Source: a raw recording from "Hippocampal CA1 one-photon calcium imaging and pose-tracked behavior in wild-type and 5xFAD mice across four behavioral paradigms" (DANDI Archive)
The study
A collection of one-photon miniscope recordings from hippocampal CA1 of freely moving wild-type and 5xFAD mice in open fields and a contextual fear task, made for asking how CA1 cells represent place, movement, objects and context across days, genotypes and treatments.

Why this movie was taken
It is one session of many, not chosen for its content. Wild-type male H32, 8 months old, explores a 44 x 44 cm arena with four fixed objects, day 1 of 4. GCaMP6s (AAV, CAG promoter) brightens as calcium rises in active neurons, seen through a GRIN lens over dorsal CA1. Left: fluorescence. Right: local dF/F rise above each pixel's 30th percentile, diffuse background subtracted, black 0 to white +50.3%; field-wide changes show only on the left. 169 frames, about 0.35 s apart, each averaging 7 raw frames, so fast events are blurred; 2.53 µm per pixel. Rigid motion correction; no bleaching correction; compression leaves blocky texture. The clip starts 75 s into the session. The animal is not shown. Scored behaviour: 2 s mean speeds 1-7 cm/s, fastest about 16-36 s; object visits at 4.6-5.4, 12.7-16.0, 24.5-27.0, 31.9-32.8 and 53.8-58.1 s (intermittent); rearing 10.1-11.2 and 36.8-37.3 s; mostly centre zone 37.5-48.1 s.

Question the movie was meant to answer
Which cells change in fluorescence, when and where in the field, and does any change accompany movement, location, rearing or object visits?

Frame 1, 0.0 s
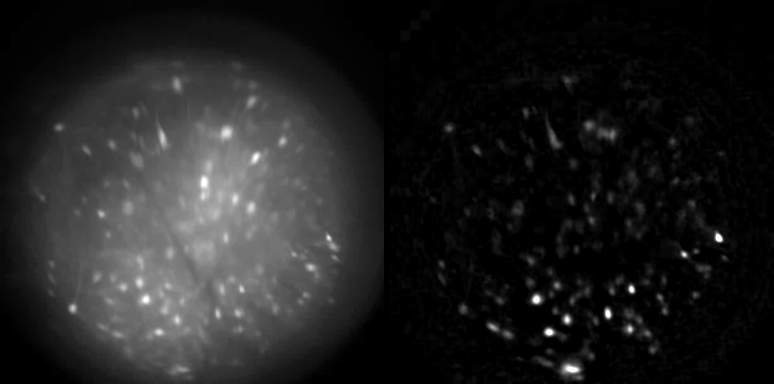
This is dorsal CA1 of a mouse exploring an arena, where pyramidal neurons combine entorhinal and CA3 input, under the control of local interneurons, into sparse firing. In other CA1 recordings, many pyramidal cells fire at particular places, and some also follow speed or objects. Spikes open voltage-gated calcium channels. GCaMP6s brightens as calcium enters, then fades over a second or more as calcium is cleared and released from the sensor, so each flash is a slow trace of a spike burst. The CAG promoter is not restricted to pyramidal cells, so interneurons may be included. The recording asks which cells rise during movement, rearing or object visits.

At the start, no object visit or rearing is scored, yet a sparse subset is already elevated. The strongest dF/F lies in compact somata across the lower field, a cluster at its lower edge and one cell near the right margin. Resting brightness is a different matter: the very bright cell near the centre has little dF/F, so it probably has high expression or steadily high calcium. A spindle-shaped cell near the top, with a tapering process, is modestly elevated. The dark oblique band is probably a blood vessel absorbing light. One frame cannot show whether these signals are rising or decaying.

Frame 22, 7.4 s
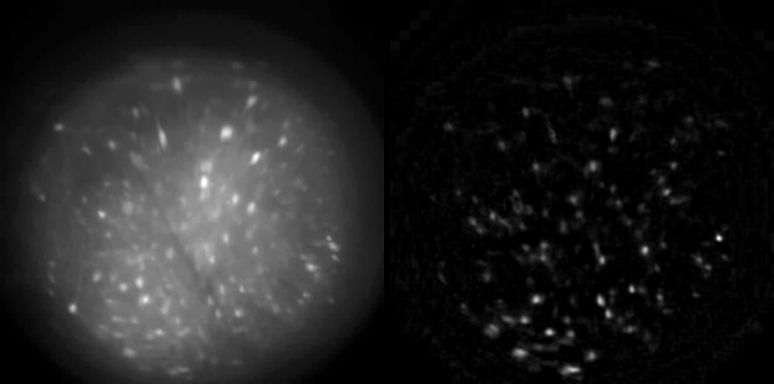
CA1 activity passes from one sparse subset to another. The somata elevated at the start, including the lower-edge cluster and the right-margin cell, dim smoothly and at different rates, and several keep more than half their signal after 4-5 s. Slow calcium clearance and slow release from the sensor, following firing before the clip, could explain this as well as continued firing.

New cells rise in turn. By 1.4 s, signal flares beside the very bright central cell and largely fades by 3.5 s, while that cell itself stays steady, so the flare probably comes from neighbours. An upper cell and a lower one rise between 2.5 and 3.2 s and then decline slowly, the expected fast-rise, slow-decay shape of a burst.

A modest left-central group begins to rise at 4.3 s, just before the scored object contact (4.6-5.4 s), so contact cannot have started it; approach or place could. The larger recruitment comes after contact: about a dozen scattered somata rise between 5.7 and 6.4 s, including one with a thin process, probably a dendrite, and a lower-edge cell brightens by 7.4 s. Place, departure or movement could explain this, and one visit cannot separate them.

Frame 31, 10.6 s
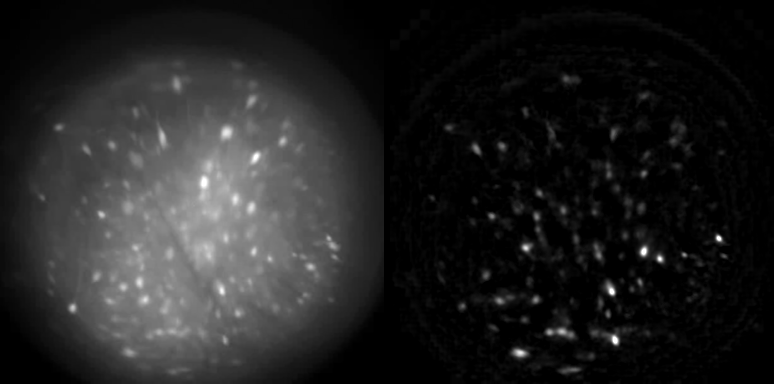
A second hand-over takes place: the earlier subset winds down, then a few strongly active cells replace it. Much of the population active after the object visit dims by 9.2 s, including the soma with the thin process. That fits calcium clearance after firing stops. The right-margin cell fires again, jumping at about 8.1 s together with a smaller soma roughly 100 µm inward of it; both were also lit at the start, so the two may share input. A lower-edge cell climbs more gradually, from 7.4 to about 8.9 s.

At 9.6 s a cell just right of the vessel jumps up between neighbouring samples. A cell below it climbs by 9.9 s, while one further right re-brightens from a modest level. By 10.6 s a neighbour of that last cell and a left-central cell have joined. The first rises precede the scored rear (10.1 s), so rearing cannot simply have triggered them; preparation, place or posture remain possible. The field-wide glow also rises by a few percent around rear onset, but one rear cannot establish coupling.

Faint streaks beside the vessel and a rim arc may be residual brain motion rather than activity.

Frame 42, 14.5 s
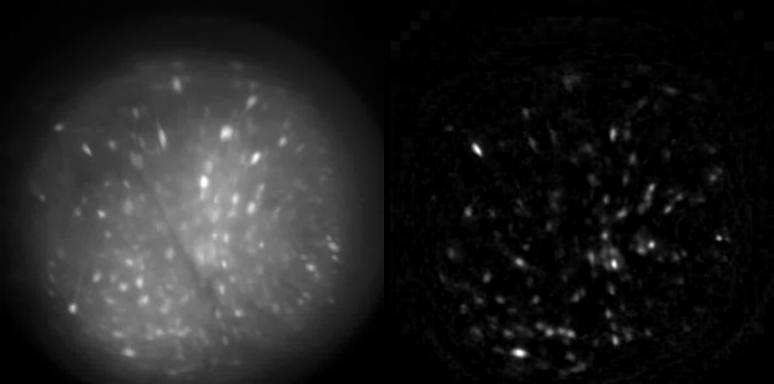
CA1 changes its active subset again as the scored rear ends and the animal comes to an object. The three strongest cells right of the vessel lose about half of their signal or more by 12.8 s, consistent with their bursts ending and calcium clearing. An upper-left cell, faintly active at 10.6 s, jumps by 11.0-11.3 s, and a thin process, probably a dendrite, briefly lights with it. Its soma stays bright through 14.5 s but falls smoothly the whole time, so one burst followed by slow clearance, over several seconds in this cell, is enough to explain it.

Two upper neighbours rise by 12.0 s, before the object visit begins (12.7 s), so approach or place fits them better than contact. A central cell peaks near visit onset and has lost much of its signal by 13.8 s. Late in the visit, between 14.2 and 14.5 s, a tight group right of the vessel rises almost together with several scattered cells elsewhere; a lower-edge cell had re-brightened at 13.5 s. Such closely timed onsets suggest shared input. The surrounding haze is probably out-of-focus neurons or neuropil. These cells differ from the left-central group of the first visit, but this is also a different object, so the comparison cannot test for an object response.

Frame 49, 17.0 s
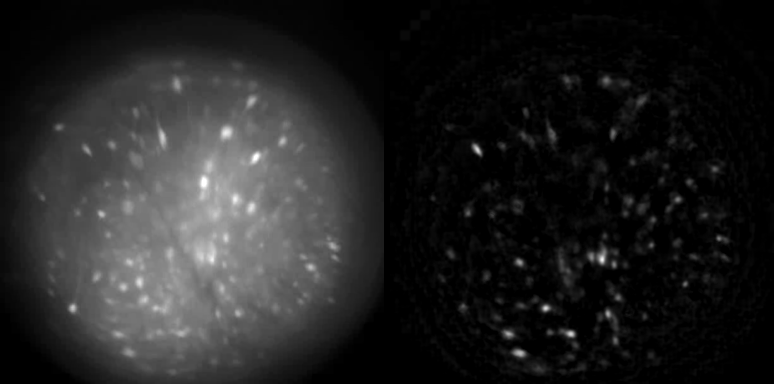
Activity passes between immediate neighbours in CA1 as the mouse leaves one object (14.8 s), enters the centre zone, touches another (15.4-16.0 s) and begins to walk faster, at about 6 cm/s. In the tight group right of the vessel, the cell that led at 14.5 s stays bright to about 15.2 s, then dims. Its neighbours toward the vessel climb from 14.9 s, and one dominates by 16.3 s. Adjacent cells therefore fire at different moments, so shared haze cannot explain the whole group, although overlapping cells blur its members. The soma to the group's right also fades, consistent with calcium clearance.

A lower-edge cell jumps by 14.9 s, one of a dozen or so scattered onsets packed into less than a second, and then decays slowly. Another lower cell stands out by 16.3 s, as does one near the top, while the spindle-shaped cell and its process strengthen gradually from about 15.2 s. Departure, speed or place could drive these late rises. The second object is the one touched near 5 s, yet the cells that rose then do not rise again, which weakens a simple object response.

The diffuse streak beside the vessel at 16.7-17.0 s is probably a shift of the vessel's shadow or out-of-focus signal, not a soma.

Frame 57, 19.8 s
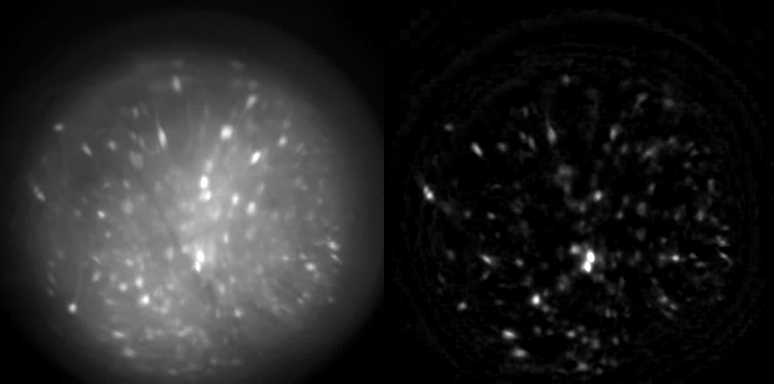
While the mouse walks at about 6 cm/s, mostly in the centre zone, CA1 recruits new cells one after another, as expected if it is crossing successive place fields, though speed could also drive them. In the tight group right of the vessel, the cell that dominated at 17.0 s fades while its neighbour on the vessel side overtakes it by 18.1 s and stays bright to 19.8 s; that plateau may be slow clearance, renewed firing or sensor and display limits. A third soma directly below joins by 19.5 s. Its separate onset supports distinct neurons rather than shared haze.

Distant cells join too: one left of the vessel rises by 18.1 s and is strong by 18.8 s, while a left-margin cell climbs from about 18.1 to 18.8 s. One on the right brightens by 19.5 s. These scattered onsets argue against a local calcium wave. The lower-edge and upper-left cells decline slowly, consistent with calcium clearance. The diffuse glow of the whole field also rises, which suggests that neuropil and out-of-focus cells become more active with walking.

By 19.8 s a soma appears just below the very bright central cell; such a neighbour may have contributed to the flare there at 1.4 s.

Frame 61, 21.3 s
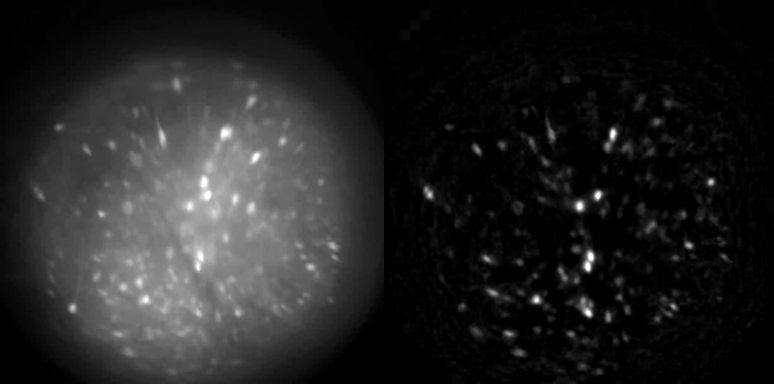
CA1 keeps adding cells as the mouse walks at about 4 cm/s between wall and centre, before earlier ones have cleared their calcium, so the glowing subset is larger than the set firing at this instant. The soma below the very bright central cell strengthens by 20.2-20.5 s. A separate neighbour to its lower left rises from faint at 19.8 s to one of the strongest signals by 20.5 s, then starts to fall just after 20.9 s, as after a short burst.

A brightly resting upper cell climbs over the same second while the soma just beneath it rises only modestly, so resting brightness again does not mean inactivity. A small cluster below the tight group emerges by 20.5 s. Two right-side cells appear only at 21.3 s, one nearer the margin and one, weaker, further in.

The tight pair persists, whereas the upper-left and left-margin cells fade. The diffuse glow of the field peaks here, about a tenth above its level at 14 s, while the steady central cell does not brighten with it, so background neuropil and out-of-focus cells rather than illumination probably account for the gain. No object visit or rear is scored; successive place fields or speed fit best.

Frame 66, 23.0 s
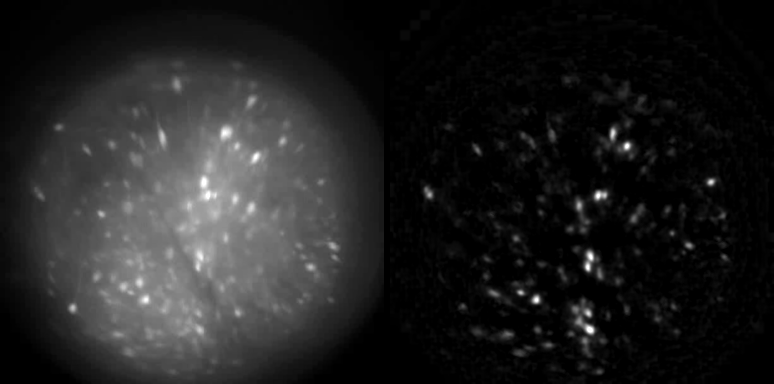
CA1 continues its relay although the mouse has slowed to about 1 cm/s by the wall, before the next object visit (24.5 s), and several handovers again occur between close neighbours. To the lower right of the brightly resting upper cell, a soma faint at 21.3 s is strong by 22.0 s, peaks near 22.3 s and has lost about a quarter of its signal by 23.0 s, the shape of a short burst. Below the very bright central cell, the active soma gains a partner beside it from 22.3 s, while the neighbour to its lower left falls to half its peak by 23.0 s, consistent with calcium clearance.

The small cluster below the tight group also expands: a soma at its lower end emerges by 22.3 s and becomes its strongest member by 23.0 s, so several neurons with separate timing probably contribute to it. The tight pair and right-side cells remain elevated, whereas the spindle-shaped cell fades. New cells start while the mouse slows, so higher speed is a poor explanation for them; position, or internally generated firing during slowing, remains possible. The diffuse glow, in contrast, falls with the speed. The faint upper haze at 22.7-23.0 s is probably out-of-focus signal or residual motion.

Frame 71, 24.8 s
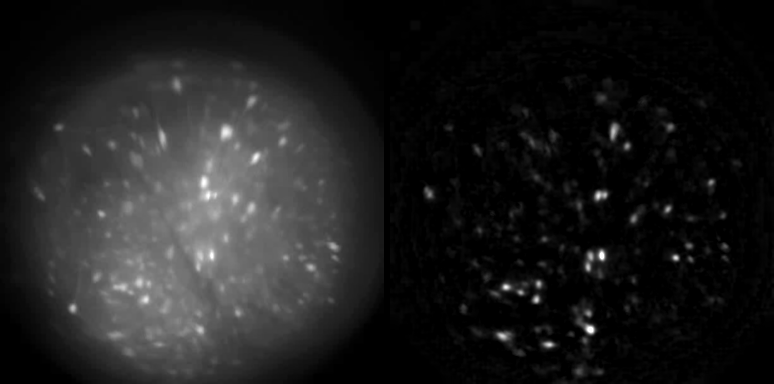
CA1 brings in a largely new set of cells as the mouse, barely moving by the wall, reaches an object, while the earlier burst signals wind down. A cell to the right rises by 23.4 s. By 23.7 s, a lower-right cell and a lower-left one have jumped, and two lower-edge somata have strengthened. A neighbour in the lower-left group joins at 24.1 s. In the tight group right of the vessel, the older pair dims as a soma on the side away from the vessel appears at 24.1 s and dominates by 24.4-24.8 s.

These onsets precede scored contact (24.5 s), favouring approach, place or object view over touch. The new tight-group cell lies where the cell that dominated at 16.3-17.0 s was, about 40 µm from the one that led at 14.5 s, so it is probably the former firing again. That cell was active near a different object, so it is not tied to this one.

The soma beside the brightly resting upper cell fades, as do upper members of the cluster below the tight group, consistent with calcium clearance. That cluster's lowest soma holds a plateau, probably through continued firing. The diffuse glow reaches a low, some 17% below its peak at 20 s, as expected if background activity follows movement.

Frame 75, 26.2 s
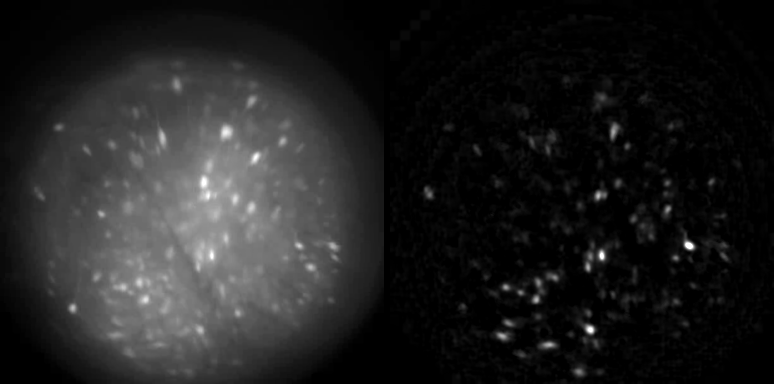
As the mouse leaves one object (25.4 s), crosses into the centre zone and reaches another (26.1 s), CA1 adds few strong new responders while most cells recruited during the approach wind down. The clear exception is a right-side soma, only weakly lit at 24.8 s after a smaller event near 21.3 s, which climbs from 25.9 s and is among the strongest signals by 26.2 s. A thin process brightens with it, probably a dendrite carrying the same burst's calcium. Its closely placed neighbour, already active before contact, fades meanwhile, so activity again passes between adjacent cells. The jump starts between the two scored contacts, so touch is unlikely to have started it; movement, a new place, posture or approach to the next object fit better.

Smaller rises appear beside the lower-left group by 25.5-25.9 s and near the pair below the very bright central cell at 25.9 s. That pair and the lower-left cells dim, consistent with calcium clearance. The dominant tight-group soma and the lowest cluster soma lose only about 15% of their signal, which slow clearance could explain without further firing. A diffuse right-central patch at 26.2 s may be out-of-focus cells or neuropil.

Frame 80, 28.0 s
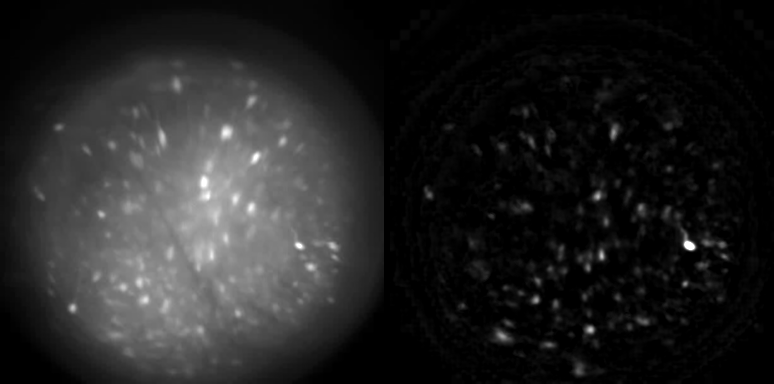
CA1 activity narrows to one dominant neuron as the object visit ends (27.0 s) and the mouse moves at its fastest scored speed, about 7 cm/s. The right-side soma keeps strengthening to about 27.6 s and stays very bright to 28.0 s. Raw fluorescence confirms this where dF/F reaches the top of its display range. A rise lasting well over a second means that spikes kept arriving, past the end of scored contact, so contact alone does not explain it. Its curved process stays lit, strengthening the dendrite reading; the calcium there probably reflects spikes spreading back from the soma, although local synaptic input could add to it.

Most approach-recruited cells wind down. The dominant tight-group soma and the lowest cluster soma now dim steadily, consistent with reduced firing and calcium clearance. Weak newcomers include a diffuse left-central patch from 27.3 s and a small soma below the dominant cell at 28.0 s. The right-central patch gives way to a compact spot by 27.3 s, probably a neuron emerging from blurred neighbours.

The diffuse glow of the field climbs by about 16% from its low at 24.8 s. It thus rises with movement while the strongly lit somata become fewer, so background and single cells do not report the same thing.

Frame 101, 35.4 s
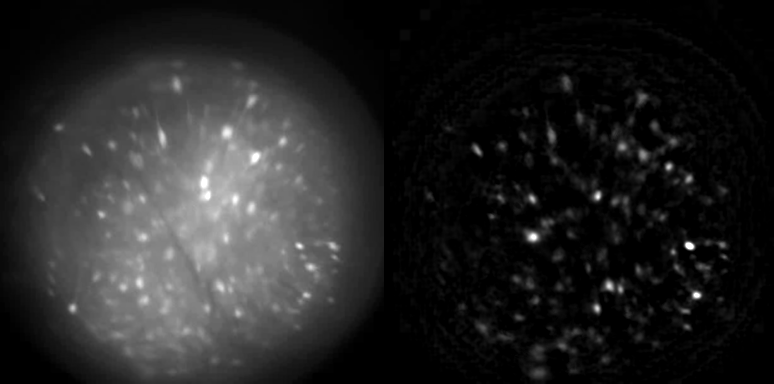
CA1 keeps one neuron lit for seconds while others turn over around it, then recruits a new set as the mouse enters a corner (35.0 s). The dominant right-side soma strengthens to about 29-30 s, then falls slowly and smoothly through the object visit (31.9-32.8 s), still holding about three quarters of its peak at 35.4 s. The display limit hides this decline, which slow clearance can explain without further firing. Its process begins to fade earlier, from about 30.5 s, and loses most of its signal by 33.3 s while the soma loses little, probably because thin dendrites clear calcium faster.

An upper-left cell and a lower-left one jump by 29.1 s, then decay over several seconds, as after a burst. A cell nearer the centre and one at the lower edge follow by 30.5 s.

The soma below the very bright central cell, weak at 31.9 s, is strong by 32.9 s and persists. The rise starts during contact, but this cell did not begin firing at earlier visits to the same object, so a place field is at least as likely. Between 34.7 and 35.4 s, left-central, lower-right and upper-right cells brighten together as the mouse enters the corner, with no visit or rear scored; the next rear (36.8 s) is over a second away, so place fits better.

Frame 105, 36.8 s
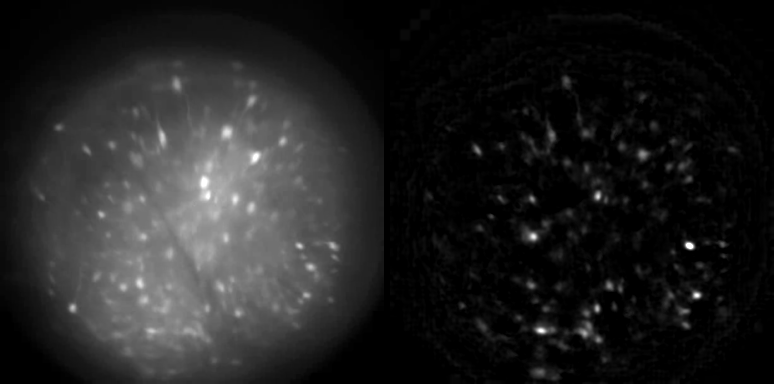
CA1's corner subset winds down, and a small new one appears along the lower field as the second scored rear begins (36.8 s). The left-central cell, the strong lower-right cell and several upper-right cells dim at different rates, consistent with calcium clearance after bursts. The right-side soma that dominated earlier still fills the dF/F range, but its raw fluorescence keeps falling smoothly, so it need not be firing. The soma below the very bright central cell fades only gradually.

A patch near the vessel's lower end rises by 36.1-36.5 s, before the rear. To its left, a faint lower cell jumps between 36.5 and 36.8 s, the abrupt onset of a burst. Rear onset, posture or place could explain it. The group differs from the cells that rose strongly around the first rear, and the field-wide glow falls here whereas it rose then, so no shared rearing response is evident.

The lower signal is drawn out sideways, and thin upper processes sharpen at the same moment: dendritic calcium, or slight tissue shift as the head rises.

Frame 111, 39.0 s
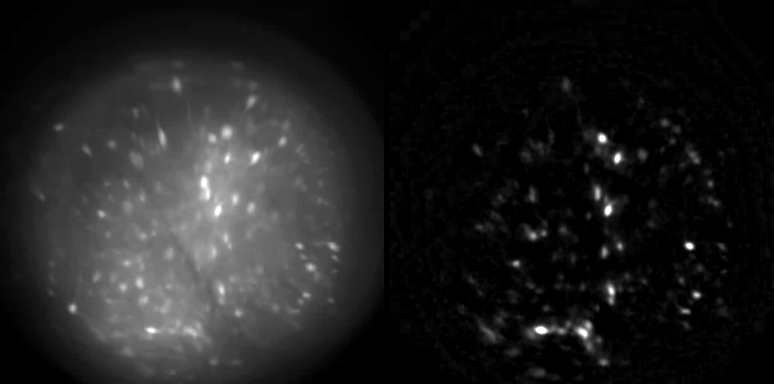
CA1 switches on a new set of neurons just after the rear ends (37.3 s), as the mouse is scored mostly in the centre zone (from 37.5 s) and slows to about 1 cm/s. An upper soma rises by 37.9 s and is strong by 38.3 s. A soma below the pair beneath the very bright central cell emerges over the same frames, then one between them strengthens from 38.3 s. A second upper soma jumps by 38.6 s, and by 39.0 s a cell beside the vessel's lower part and another at its lower end are strong. Most of these cells form a rough column but do not fire in order along it, which argues against a spreading calcium wave. Position is a candidate, but the zone label changed straight from corner to centre while the mouse moved slowly, so the displacement may be small; the end of rearing or slowing down could also contribute.

The lower cell that jumped at rear onset strengthens until about 38.3 s, so spikes kept arriving after the rear ended. Its sideways extension persists, favouring a neurite or neighbouring cells, while the upper processes and the vessel's sharp outline fade, favouring a transient focus shift for those.

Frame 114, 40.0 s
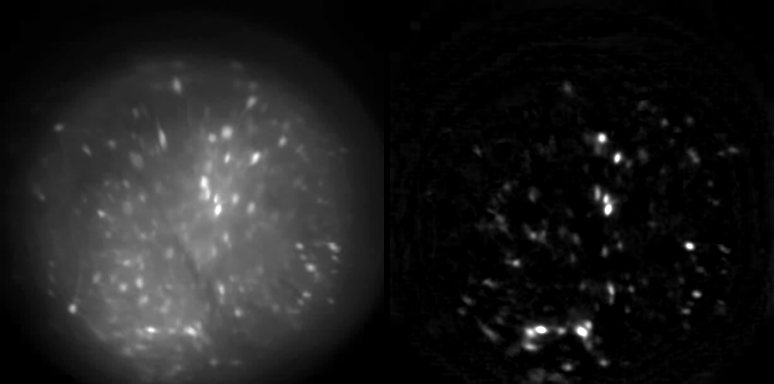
CA1 keeps most of this set lit, with the mouse nearly still in the centre zone, while new neurons join it. A small soma immediately above the strong soma below the very bright central cell is barely visible at 39.0 s, distinct by 39.3 s and strongest at about 39.7 s. It appears as a separate peak beside its neighbour, so the rise is probably its own burst rather than light spilling over. The soma between that neighbour and the central cell dims, and the cell beside the vessel's lower part fades steadily, consistent with calcium clearance after a short burst.

The strong soma below the central cell still brightens, so it is probably still firing. The two upper somata peak near 39.3 s and then slip back, and the right-side cell continues its long smooth decline, so neither needs further spikes over this second. The soma near the vessel's lower end strengthens, and at 40.0 s signal appears on the outer side of the cell active since rear onset, perhaps from a neighbour. No visit or rear is scored; a sustained position could explain the steady membership, but so could slow clearance.

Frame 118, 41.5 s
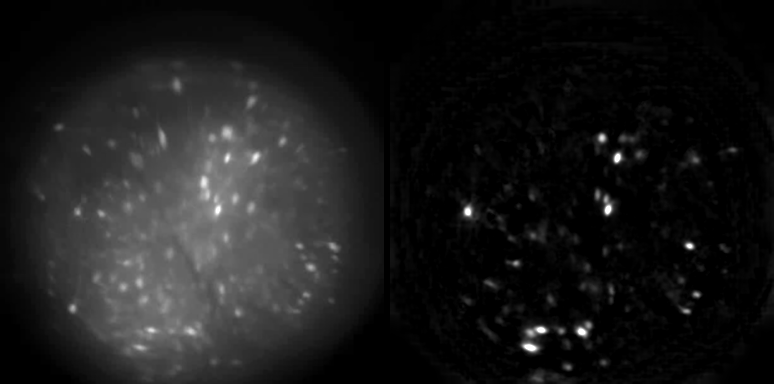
CA1 adds two neurons, nearly 400 µm apart, while part of the earlier set winds down. Just below the cell active since rear onset, a soma faint at 40.0 s climbs through 40.4 s and is one of the strongest signals by 40.7 s. Its separate peak and later rise support the earlier guess that the new signal there came from a neighbour. A left-side cell with no clear signal at 40.4 s appears at 40.7 s and keeps strengthening to 41.5 s, when it also stands out in raw fluorescence. A rise lasting most of a second suggests spikes still arriving, not one brief burst.

The second upper soma, which had been fading, jumps again at 41.1 s, a clear second burst. The strong central soma also strengthens slightly. The small soma above it fades, as do the first upper soma, the cell beside the vessel's lower part and, very slowly, the right-side cell, consistent with calcium clearance.

Meanwhile the diffuse glow of the whole field falls by about 15% between 39.3 and 41.5 s, although the new somata are bright. This accompanies the near-standstill, about 1 cm/s, and suggests that background neuropil and out-of-focus cells quieten when movement stops. With no visit or rear scored, internally driven firing or a small move could explain the partial turnover.

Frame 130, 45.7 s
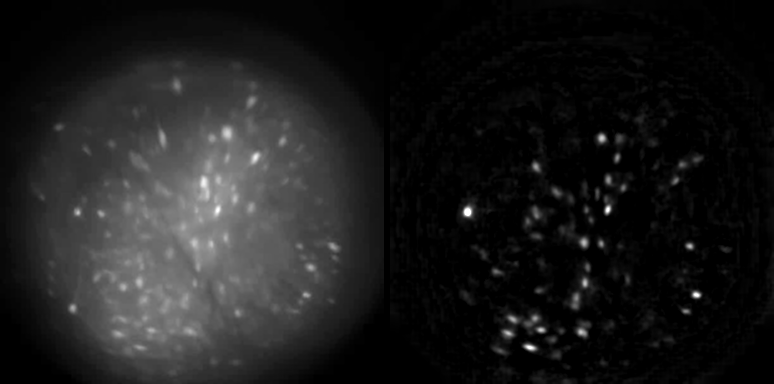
CA1 shifts from slow one-by-one turnover to an abrupt recruitment of many cells. Until about 45.0 s, much of the earlier set winds down: the second upper soma, the right-side cell and the lower-edge somata dim, consistent with reduced firing and calcium clearance. The left-side cell strengthens to 42.5 s and then decays smoothly beneath the display limit. A soma near the vessel rises by 42.2 s, and a lower-right cell fires again by 44.3 s. The diffuse glow bottoms out at 42.5-44 s, about 30% below its level in the corner at 35 s, then begins to recover.

Between 45.0 and 46.1 s, moderate signals appear together in left-central cells, a column along the vessel and a lower-left cluster, several also visible in raw fluorescence. About fifteen somata start within a second, the tightest cluster of onsets so far. A shared input is likely. The mouse moves at only about 1 cm/s, a state in which sharp-wave ripples can recruit many cells at once, but no field potential was recorded, and synchronous CA1 ensembles outside ripples have been seen in new environments (PMC12517686). Steady positions of persistent cells argue against a sideways shift, though a focus change could contribute. No visit or rear is scored.

